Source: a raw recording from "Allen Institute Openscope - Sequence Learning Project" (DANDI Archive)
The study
Head-fixed mice on a running wheel passively watched three 2 s greyscale natural movie clips (A, B, C) while two-photon microscopy imaged four visual cortical areas at two depths each. Random-order sessions came before and after training with the fixed order A-B-C. The project asks whether cortical neurons come to predict a learned sequence, and whether this is common to several areas.

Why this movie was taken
It is one excerpt of many, not chosen for its content. Awake female mouse 688426 (148 days; Cux2-CreERT2;Camk2a-tTA;Ai93), primary visual cortex, 279 µm deep, 48 min into a training session (repeats 482-492 of 500; two earlier training sessions on record). GCaMP6f in upper-layer excitatory neurons brightens when a cell fires. Left: fluorescence, fixed contrast. Right: dF/F against each pixel's median in this clip, 0% black to +62% white, so steady brightness is removed; flickering speckle is noise. 142 frames, 0-59.32 s, about 0.42 s apart, each averaging 4 raw frames; smoothed and shrunk; 1.2 µm per pixel. Motion-corrected by the authors. Clips run back to back: C from 0.8 s, A from 2.8 s, B from 4.8 s, repeating every 6 s. Mean running (3 s bins): 4 cm/s at 0-3 s, 16 at 12-15 s, 3 at 15-18 s, 26 at 18-21 s, 1 at 42-45 s, otherwise 0.

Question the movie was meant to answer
Which cells change in brightness, when, and is there any relation to clip identity, sequence position or running?

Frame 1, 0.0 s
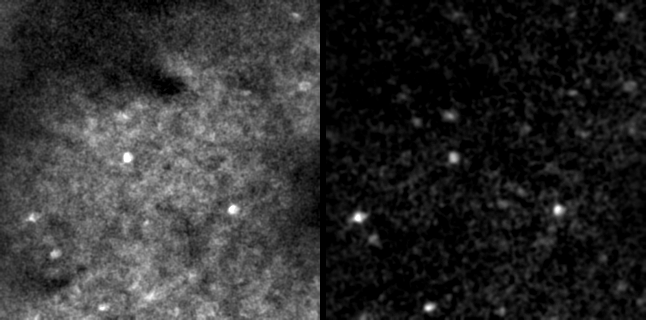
This is a patch of primary visual cortex nearly 0.4 mm across, where Cux2-lineage excitatory neurons of the upper layers carry GCaMP6f. Each neuron combines thalamic and local input with feedback from higher areas and signals of arousal and movement. When it fires, calcium enters through voltage-gated channels and the sensor brightens, fading over several hundred milliseconds. In this same mouse line many single spikes go undetected even at high zoom (PMC8060029), so one bright soma probably reports a recent burst, and a dark one may still fire single spikes. After roughly 1,500 A-B-C repeats, if both earlier sessions ran their full 500, the question is whether firing follows the clip's images, its place in the order, or running.

The network is sparsely active now, 1.3 s into clip B, with the mouse moving slowly on average. Three somata stand clearly above their own medians, one near each side of the field and one at the lower edge, while a fourth, left of centre, is more modestly raised. Another bright soma at lower left barely registers in dF/F, so it is near its usual level. Most other neurons show no clear burst within a diffuse glow, probably from dendrites and axons; the dark patches are probably blood vessels or their shadows. One frame cannot link these cells to clip B.

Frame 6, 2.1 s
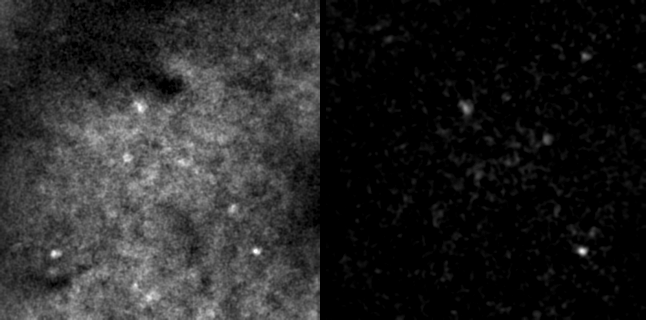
The active set turns over almost completely as clip B gives way to C, with different neurons firing briefly one after another rather than the population rising together. The soma left of centre was at the start of a transient at 0.0 s: it climbs to a peak by 0.4 to 0.8 s, then sinks almost to its median by 2.1 s, probably as firing stops and calcium is cleared. Because its rise begins before C appears, C's images cannot have triggered it; late-B content, anticipation or spontaneous firing remain possible. The other three initially active cells fade sooner, within roughly 0.4 to 1.3 s.

During C, a lower-right soma switches on at 1.7 s, 0.9 s into the clip, together with a weaker central one. The lower-right soma is already declining at 2.1 s, while a cell below the dark vessel brightens, 1.3 s into C. Such staggered firing would suit neurons tuned to different movie moments, but one pass cannot show tuning, and the coarse running average cannot separate out movement. The steadily bright lower-left soma shows no clear transient.

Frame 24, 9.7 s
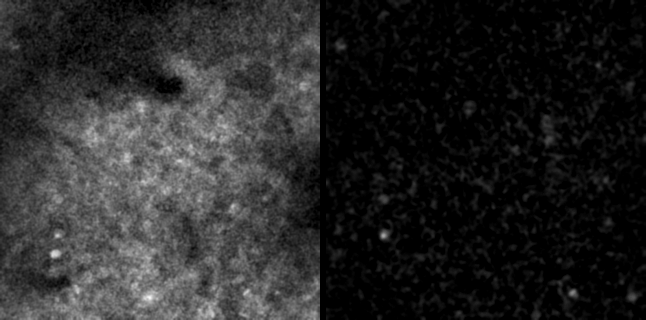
The active set keeps turning over while the mouse averages no running from 3 s on, so these neurons do not need locomotion to fire. The cell below the dark vessel climbs to the strongest response so far by 2.5 s, 1.7 s into C and before A appears, so A's images did not start this burst; it carries into A and fades. It stays modestly raised from 4.6 to 7.2 s, too long for GCaMP6f decay alone, suggesting occasional further spikes, then bursts strongly again at 7.6 s, 0.8 s into the next C. By 9.7 s, 0.9 s into A, it is near its median. Two bursts, both starting in C, make it a C candidate rather than an A one.

At 5.9 s, 1.1 s into B, several neurons are raised together, the strongest toward the right side. They are not the cells that were bright one cycle earlier at 0.0 s, so any shared mid-B timing lies in the population rather than in these individual cells. Now a soma just above the steadily bright lower-left cell is active, with weaker ones at lower right.

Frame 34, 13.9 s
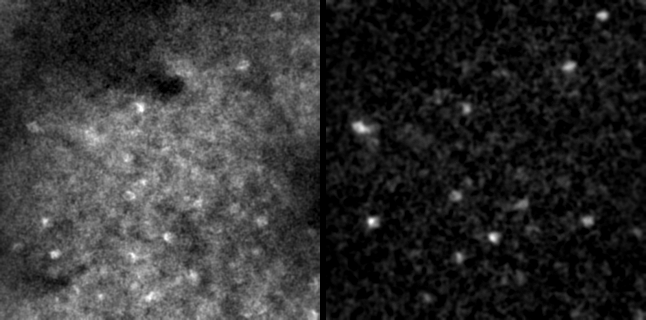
The network moves from brief, scattered firing to its broadest activation so far, about ten clear somata at once by 13.9 s, in a bin when the mouse averages 16 cm/s. Until then cells take turns: the soma above the steady lower-left cell peaks in A at 10.1 s and is nearly silent by 11.8 s, when its neighbour beside the steady cell fires a very strong transient, 1.0 s into B, that largely clears by 12.6 s.

The right-sided soma that led at 5.9 s in the last B fires again at 12.2 s, 1.4 s into this one, so it becomes a mid-B candidate. The cell below the dark vessel bursts as C begins (13.0 s), its third C in a row, though at progressively earlier moments (1.3, 0.8 and 0.2 s), which is loose timing for a visual response. An upper-right soma starts late in B, so C cannot have triggered it.

Diffuse fluorescence climbs with the somata, suggesting livelier neuropil. In other V1 recordings, running raises visual gain, probably through arousal pathways. Clip C and running coincide here, so this pass cannot separate them. Steadily visible structures keep their sharpness, so a focal shift is not needed to explain the new cells.

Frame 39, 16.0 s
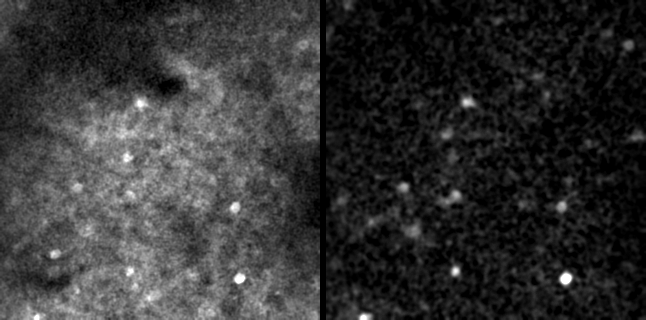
Broad activity persists through the end of C, with the diffuse signal highest at 14.7 s, then dips at 15.6 s before about ten clear somata are active again at 16.0 s, 1.2 s into A. Within it the strongest cells take turns. A right-sided soma rises late in C (14.3 s), peaks at 14.7 s, still before A, and is well down by 15.6 s. An upper-left soma follows at 15.1 s, then a left-central one at 15.6 s, almost alone. At 16.0 s a lower-right soma that was weakly raised at 15.6 s jumps to the strongest signal, probably a fresh burst.

A soma below the dark vessel also fires in A, slightly closer to the vessel than the cell that burst in each C so far, so it is probably a neighbour and not evidence that that cell follows A. Broad activity in a bin averaging only 3 cm/s argues against a simple link to running speed, though that bin could hide a short bout or lingering arousal. Several cells drop out together at 15.6 s and return as the diffuse signal dips and recovers, which fits a shared fluctuation in network drive; the steadily visible structures stay equally sharp throughout, so a focal shift is less likely.

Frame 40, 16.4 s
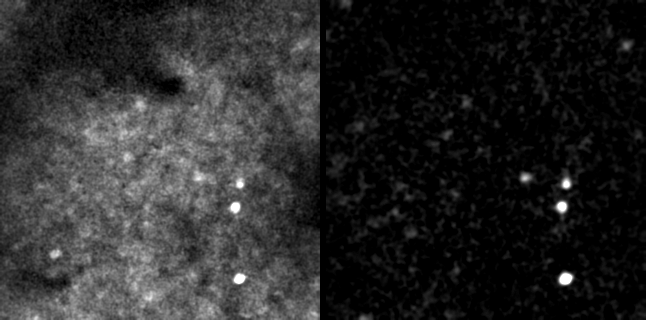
The broad co-activation at 16.0 s collapses within one frame, and by 16.4 s, 1.6 s into A, activity is concentrated in four somata in the right half. The lower-right neuron stays strongly raised, probably still firing. The soma above it climbs from modest to very bright; its immediate neighbour, the right-sided cell that burst late in C, appears again from near baseline; and a weaker cell to their left joins, suggesting new bursts.

Meanwhile most left and central somata sink together almost to their medians. GCaMP6f can decay much of the way in 0.4 s if firing stops. The diffuse signal collapses in the same frame, so shared drive to the local network probably fell, and the weaker cells also lose the glow they sat on; the ten-cell count may therefore overstate synchronous firing. The steadily visible structures keep their sharpness, so a focal shift is not needed.

At nearly this phase of the previous A (10.5 s), the soma above the lower-left cell was among the strongest; it is silent now, so if it prefers A it does not respond on every pass.

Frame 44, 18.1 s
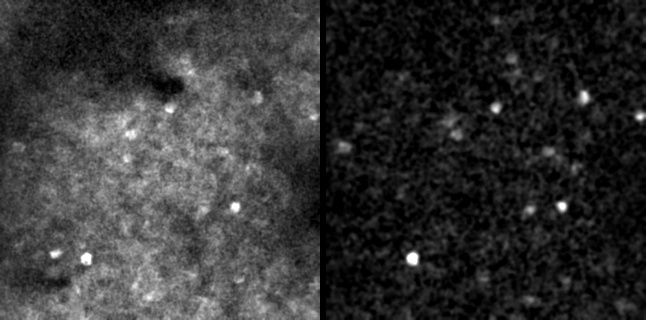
The network shifts from a few sustained firers to several newly active neurons as A passes into B, about nine of them clear by 18.1 s. The lower-right soma stays bright up to the clip change, then fades steadily to near its median by 18.1 s, as expected when firing stops and calcium is cleared. The upper cell of the right-hand pair fades similarly, while its neighbour stays strongly raised through 17.7 s and dims only slightly now, so it probably kept firing across the A-B boundary.

The soma beside the steady lower-left cell appears at 17.7 s and is strongest at 18.1 s, 1.3 s into B. It lies exactly where a cell fired in the previous B at 11.8 s, 1.0 s into the clip, and stayed quiet in between, so it is the best B-locked candidate so far, though two passes are not proof. Several upper somata and the diffuse signal rise together now. Several cells were also co-active at this phase at 5.9 s, with the mouse still, so mid-B content may contribute; but the 26 cm/s running bin is just opening, so movement or arousal remain possible. The right-edge cell was already active before 18 s.

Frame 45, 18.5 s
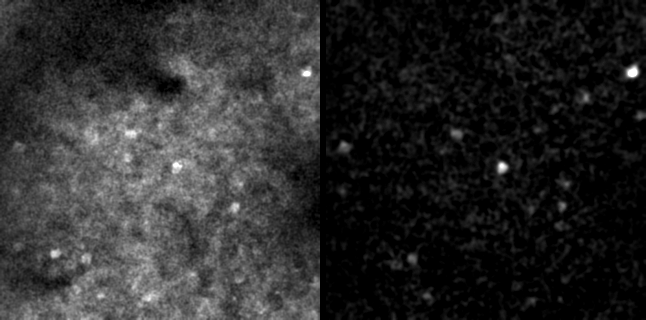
The active set turns over again late in B, with most of the 18.1 s group fading as two other somata switch on. A central soma and one near the upper-right edge go from near their medians to strong signals in one frame, probably from new bursts. They appear 1.7 s into B, before C, so C's images cannot have triggered them. An upper-right soma also started late in the previous B, but it lay elsewhere, so this is not one cell repeating.

The soma beside the steady lower-left cell falls from the strongest signal to a faint one. In the previous B this cell likewise fired about 1 to 1.4 s into the clip and was largely clear near this phase, which modestly supports B-locking.

Fewer neurons are active although this bin averages 26 cm/s, so running is not simply raising the whole population. The diffuse signal drops with them, so a brief shared drive in mid-B has probably ended.

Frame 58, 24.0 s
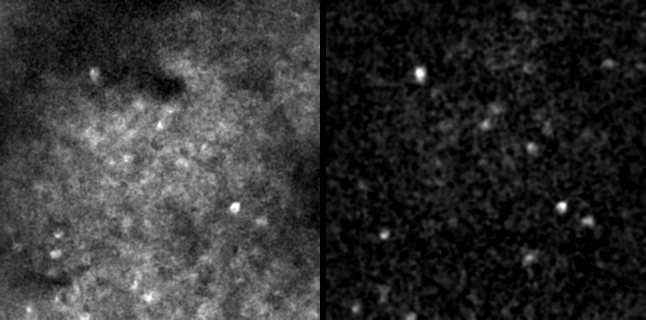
The network thins to a few neurons firing in turn through C and A, then activates more broadly in B. Both late-B cells clear by 19.4 s, and two somata near the dark vessel fire instead; the left one stays raised at 20.2 s with a neighbour and two upper-right cells.

In A, a right-sided soma is active at 21.0 s, and from 21.5 s, 0.7 s into the clip, the soma just below it dominates. These are the same two cells as the right-hand pair at 16.4 s in the last A. The lower one again outlasts the clip and is still raised at 24.0 s, in B, so its preferred moment may lie anywhere from late A to mid-B.

The soma beside the steady lower-left cell is silent now, 1.2 s into B, so if it prefers B it is unreliable. The soma above the steady cell, previously active in A, fires instead, alongside a new upper-left neuron. A right-sided soma that fired in B at 5.9 and 12.2 s joins in, strengthening it as a mid-B candidate. About nine cells are clearly raised with no running, while only three were at 19.4 s in the fast-running bin, and the diffuse signal is up too. Broad activity at 18.1 and 24.0 s, at the same phase of B, suggests the population as well as single cells may follow this part of the clip.

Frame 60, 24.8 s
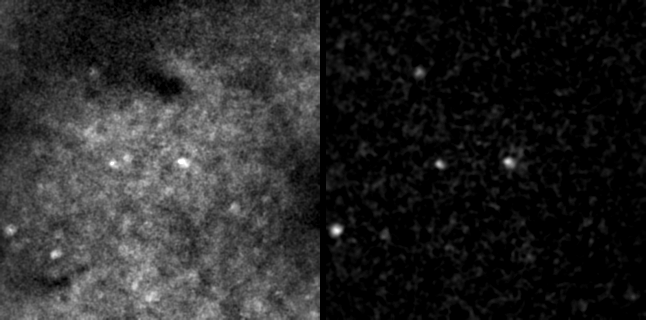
The active set turns over again as B gives way to C: the mid-B group falls silent and three other neurons switch on. The right-sided soma that had stayed raised from A into B drops sharply by 24.4 s and is near its median now. The upper-left soma and the one above the steady lower-left cell fade more gradually, as expected when firing stops and calcium is cleared. A central soma, a left-central one and one at the left edge then rise from near baseline within one frame, probably from fresh bursts.

They appear at the B-C boundary, so late-B content, anticipation or C's very first images are all possible. The central soma is the one that was weakly raised in C at 1.7 s, not the neighbour about 10 µm away that fired late in the last B (18.5 s). The left-central soma is likewise a different cell from the one that peaked left of centre at 0.8 s. Only the central cell therefore has any earlier link to C.

The diffuse dF/F also weakens, suggesting less neuropil activity after the mid-B rise. With no running, locomotion cannot explain this turnover.

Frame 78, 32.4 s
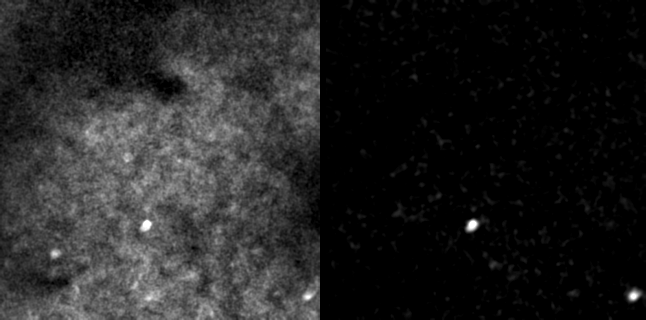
The network fires sparsely, with neurons taking turns and a near-complete lull at 28.6 s, late in A, although the mouse is still throughout. The central soma strengthens through C, so it probably kept firing beyond the clip boundary, then fades by 27.3 s. It is silent at the next B-C boundary, which weakens its recurrence candidacy.

The right-hand pair that fired in the last two As is silent in this one. Its lower cell instead saturates at 29.4 s, 0.6 s into B, and is almost clear by 31.1 s. It has now been active in three Bs in a row, twice starting in A, so B is the clip it shares across passes. The soma beside the steady lower-left cell is moderately active again at 29.9 s, 1.1 s into B; it has appeared in three of the last four Bs at nearly the same moment, so B tuning with unreliable trial-to-trial responses becomes plausible again. The number of raised cells again peaks in the second half of B, though modestly.

A cell near the lower-right corner rises during C, peaks early in A, goes quiet, then fires again in the present C. This makes it a C candidate, though its response spilled into A. A right-of-centre soma fires early in C, then a lower-central one dominates now while diffuse activity is low.

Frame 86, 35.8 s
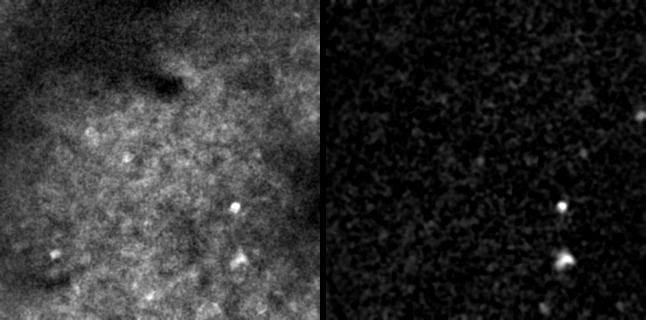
The network stays sparse as C passes through A into B, but two neurons toward the lower right now fire for longer than the usual brief transient. The lower-central soma and the corner cell fade to near their medians by 33.7 s, and an upper-right soma brightens briefly as A begins. From 0.4 s into A, a lower-right soma is strongly raised. It remains so into B, dimming gradually by 35.8 s, so it probably kept spiking beyond its first burst. It is neither the lower-right cell of 16.4 s nor the pair active at 22.3 s, and was only weakly raised at 29-30 s in B, so it has no record of preferring A.

The soma above it rises weakly at 34.1 s, then fires strongly from 35.3 s, 0.5 s into B. This is the lower cell of the right-hand pair, now raised in four consecutive Bs, sometimes beginning in the preceding A; it is a good B candidate with variable onset. The soma above the steady lower-left cell fires from early to mid-A, as at 10.1 s, so it may have an unreliable A preference, though it also fired in B at 24.0 s. The one beside it is silent 1 s into B, as expected if that B candidate misses trials. The mouse is still, so locomotion cannot explain these bursts.

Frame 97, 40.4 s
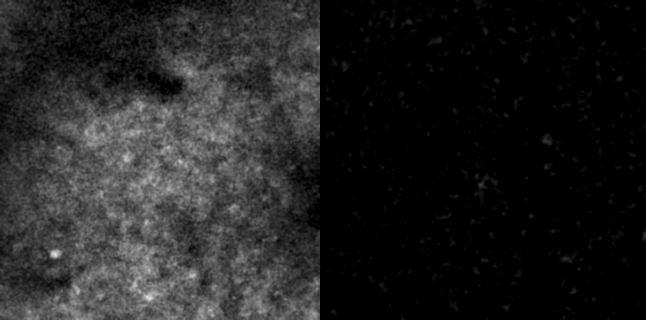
The network winds down from late-B firing into a near-complete lull by 40.4 s, 1.6 s into A. As B ends, the right-sided B candidate is almost clear by 36.6 s, while a central soma and an upper-right one appear together, 1.8 s into B. Both lie at different places from the pair that switched on late in B at 18.5 s, and the central one also fired in A at 21.5 s, so they do not support a repeated late-B response. They nevertheless precede C. In C, a lower-right neuron flashes at 37.0 s and a left-central soma fires strongly at 37.9 s, nearing its median by 38.7 s.

The long-firing lower-right soma sinks gradually over about 3 s, too slowly for GCaMP6f decay alone, so it probably kept spiking at a falling rate until about 39 s. Its activity spanned A, B and C, which fits no single clip.

Diffuse dF/F also falls, suggesting quieter neuropil. The steady lower-left cell and vessel shadow persist, making gross loss of focus less likely. Another lull fell late in A (28.6 s), but other late-A passes were active. The mouse is still throughout, so running cannot explain the change.

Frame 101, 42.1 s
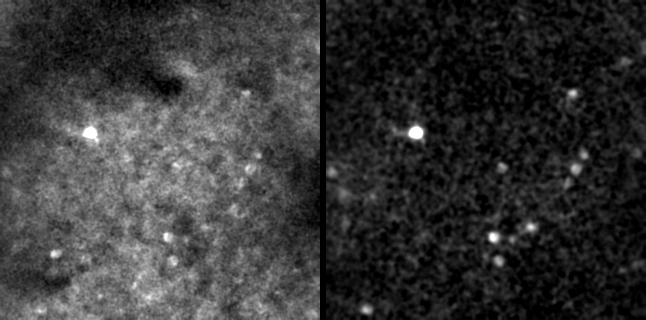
The network comes out of its lull into broad co-activation 1.3 s into B. Only a lower soma is briefly raised at 40.8 s, and the field is almost silent again at 41.2 s. One soma below the steady lower-left cell brightens at 41.7 s and stays raised. Within the next frame about eleven somata are clearly active, including a group below centre and a cluster toward the right. An upper-left neuron goes from its median to saturation, probably through an intense burst, and calcium also fills a thin process beside it, likely a proximal dendrite.

Diffuse dF/F also jumps, suggesting livelier neuropil. In every complete B so far the number of raised cells has peaked 1.0 to 1.5 s into the clip, from a handful on some passes to many at 18.1, 24.0 and now 42.1 s, and most of these peaks came without running. A population response to this moment of B, varying in strength, is therefore well supported, although the cells taking part differ greatly between passes. The 1 cm/s running bin has just opened, so movement or arousal could add to this large event.

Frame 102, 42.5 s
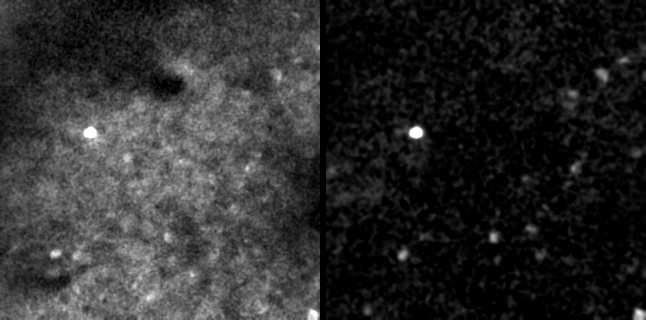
The network turns over rather than building on the 42.1 s co-activation. By 42.5 s, 1.7 s into B, most of that group is fading while other neurons switch on. The upper-left neuron stays saturated, so its decay cannot be judged, but signal in its process has dropped, probably as the thin dendrite clears calcium faster than the soma. Below centre, one soma remains moderately raised and its neighbours sink.

A soma close to the steady lower-left cell appears, but it lies about 12 µm from the B candidate beside that cell and is a separate neuron, so the candidate itself missed this B. An upper-right soma also rises; it is at the place active late in C at 20.2 s, not at those of the late-B cells of 18.5 and 36.6 s, so no single-cell late-B response is repeated here. A cell in the extreme lower-right corner, distinct from the one active in C at 32.4 s, brightens strongly before C, so C's images cannot have triggered this burst.

Diffuse dF/F falls with the fading cells, as after the mid-B peaks at 18.1 and 24.0 s. Slight movement in this bin remains possible.

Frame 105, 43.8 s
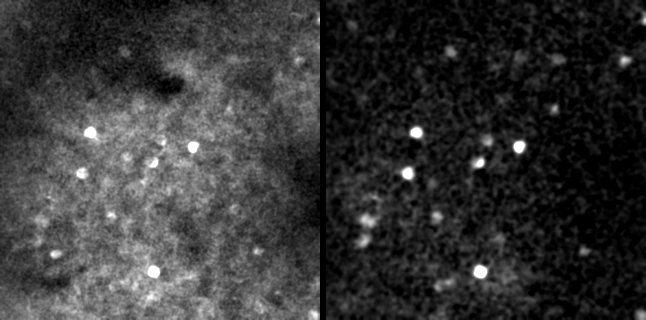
The network hands over from late-B firing to a strong, staggered activation in C, the broadest of the recording so far with nearly twenty clear somata at 43.8 s. The upper-right soma peaks at 42.9 s and is nearly silent by 43.3 s, while the corner cell stays bright across the boundary. Two central somata then switch on within one frame, about 0.5 s into C. A left-central one begins weakly and is saturated by 43.8 s, when a lower-central soma jumps from baseline to saturation and a left-edge pair appears. The upper-left neuron dims slightly, then brightens again, so it probably fired a second burst.

Because most of these rises follow C's onset, its images could drive them. Yet the strongest cells are not those that led earlier C passes: the lower-central soma lies more than 50 µm from the one at 32.4 s, and the central, left-central and left-edge cells differ from those at 24.8 s. One of the central somata has fired before, but in A (21.5 s) and across a B-C boundary (36.6 s). Broad activity at this phase of C also occurred near 13.9 s, and both passes fall in bins with some running, whereas C at 18.8 s, in the fastest bin, stayed sparse. Raised diffuse dF/F suggests livelier neuropil.

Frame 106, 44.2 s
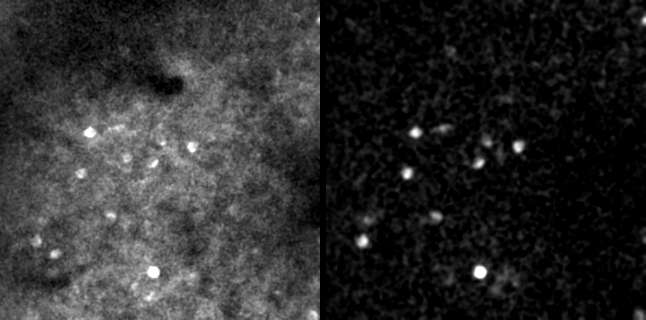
The network moves from recruiting neurons to mostly letting the C response decay, 1.4 s into the clip. The upper-left, left-central and central somata dim together but stay well above their medians, a partial fall that fits slowed firing and calcium clearance better than abrupt silence. The lower-central soma stays saturated, so its peak is hidden and it may still be spiking. The left-edge pair separates: the lower cell brightens, probably through new spikes, while its upper neighbour fades, so they are not firing as a unit. A weaker left-central soma is also raised; it is the one that fired in C at 37.9 s, about 1.1 s into the clip, so it is a modest C candidate.

Several weak upper-right signals and diffuse dF/F drop too, suggesting quieter neuropil.

An elongated structure brightens beside the upper-left soma as that soma dims. It lies on the opposite side from the thin process seen at 42.1 s, so it is a different structure and probably part of another neuron. C has not yet ended, so these transients cannot yet be said to outlast it.

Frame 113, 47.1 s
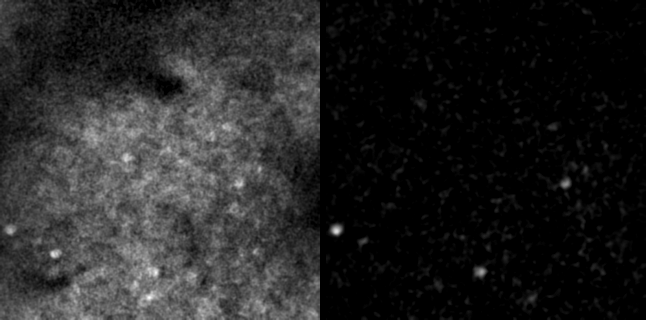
The C-linked co-activation dies away before the clip ends, leaving one neuron strongly active through nearly all of A. By 44.6 s the upper-left, left-central and central somata are faint. The lower left-edge cell dips, then recovers at 45.9 s, probably through further spikes, while most of the others stay low, which fits spiking having stopped.

The lower-central soma stays saturated until 46.3 s and then declines into B. It probably kept firing, though slow clearance from a very large hidden peak could contribute. With no clear earlier burst, its start in C is a single instance. A right-of-centre soma joins it with an intense burst at 45.9 s, 1.1 s into A, and fades within a second.

A left-edge neuron fires at 46.7 s, right at the A-B boundary and probably too early for B's images. It is the cell that switched on at the B-C boundary at 24.8 s, so it has no fixed place in the sequence. A right-sided soma rises weakly in B. The structure beside the upper-left soma brightens again at 45.9 s after that soma has cleared, supporting its belonging to another neuron. The decline begins inside the 1 cm/s bin, so running's end cannot be shown to cause it.

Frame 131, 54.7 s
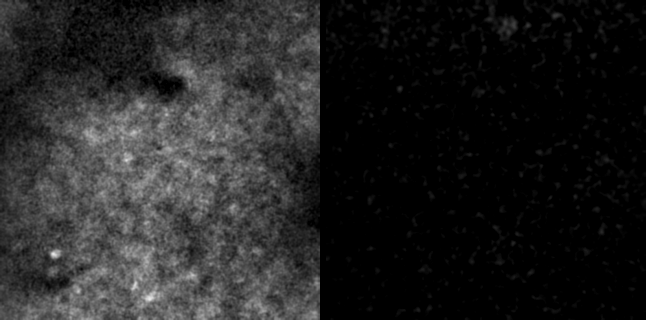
The network goes from a mid-B co-activation through staggered firing to near-silence, with almost no soma above its median at 53.4 or 54.7 s, early and late in B. About eight somata are raised at 48.0 s, 1.2 s into B, again with the mouse still, and one right-sided cell among them was also raised in mid-B at 5.9 and 42.1 s. By 48.4 s most have faded and an upper-right soma rises late in B.

A lower-right soma fires in that B, nearly clears, then saturates at 49.6 s, 0.8 s into C, and bursts again in A at 51.7 s. It fired at almost the same moment of C at 1.7 s and weakly at 7.6 and 43.8 s, so it is the best C candidate, though not exclusive to C. A below-centre soma, distinct from those at 32.4 and 43.8 s, fires in C and more strongly through A, alongside a central soma late in the clip; both drop sharply by 52.6 s. An upper-right soma that brightened as A began at 32.8 s also fires in this A.

Only weak activity marks mid-B at 53.9-54.3 s, including the late-B upper-right soma again, 1.5 s into the clip, so the mid-B response nearly failed on this pass. Diffuse dF/F falls too, suggesting quieter neuropil. The steady lower-left cell and vessel shadow persist, making gross defocus unlikely. The mouse is still, so a drop in arousal or spontaneous network fluctuation is possible, but stopping running cannot explain the lull.

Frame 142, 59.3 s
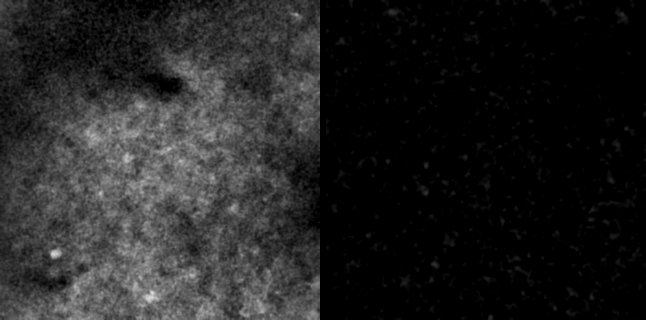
The network emerges from its lull in C, fires a staggered wave across the C-A boundary, then falls almost silent by 58.5 s, late in A, and stays nearly so at 59.3 s, 0.5 s into B. At 55.1 s, 0.3 s into C, a lower-right neuron flashes; it did the same 0.2 s into C at 37.0 s, so it may respond unreliably to C's onset. At 55.5 s a right-central soma fires almost alone, having been faintly raised in the preceding B, and clears by 56.4 s, probably after a short burst. Diffuse dF/F rises with it, as at the same phase of the previous C.

Three upper-right somata are bright as C ends (56.8 s), one of them already active across the last C-A boundary near 50.9 s, and others join in A. A soma at the lower edge is faintly raised before A, peaks at 57.2 s and fades sharply by 57.6 s. It lies well away from the lower-right corner cells, so it does not add to the C-to-A candidate of 25.7 and 32.4 s.

This third late-A lull fits a trough that usually falls late in A and early in B, before the mid-B rise, though other late-A passes were active. The mouse is still, so running explains neither burst nor lull. Individual neurons respond unreliably from pass to pass, but the population has a repeated moment in mid-B; with a fixed order, this clip cannot separate B's images from its sequence position, or show prediction.

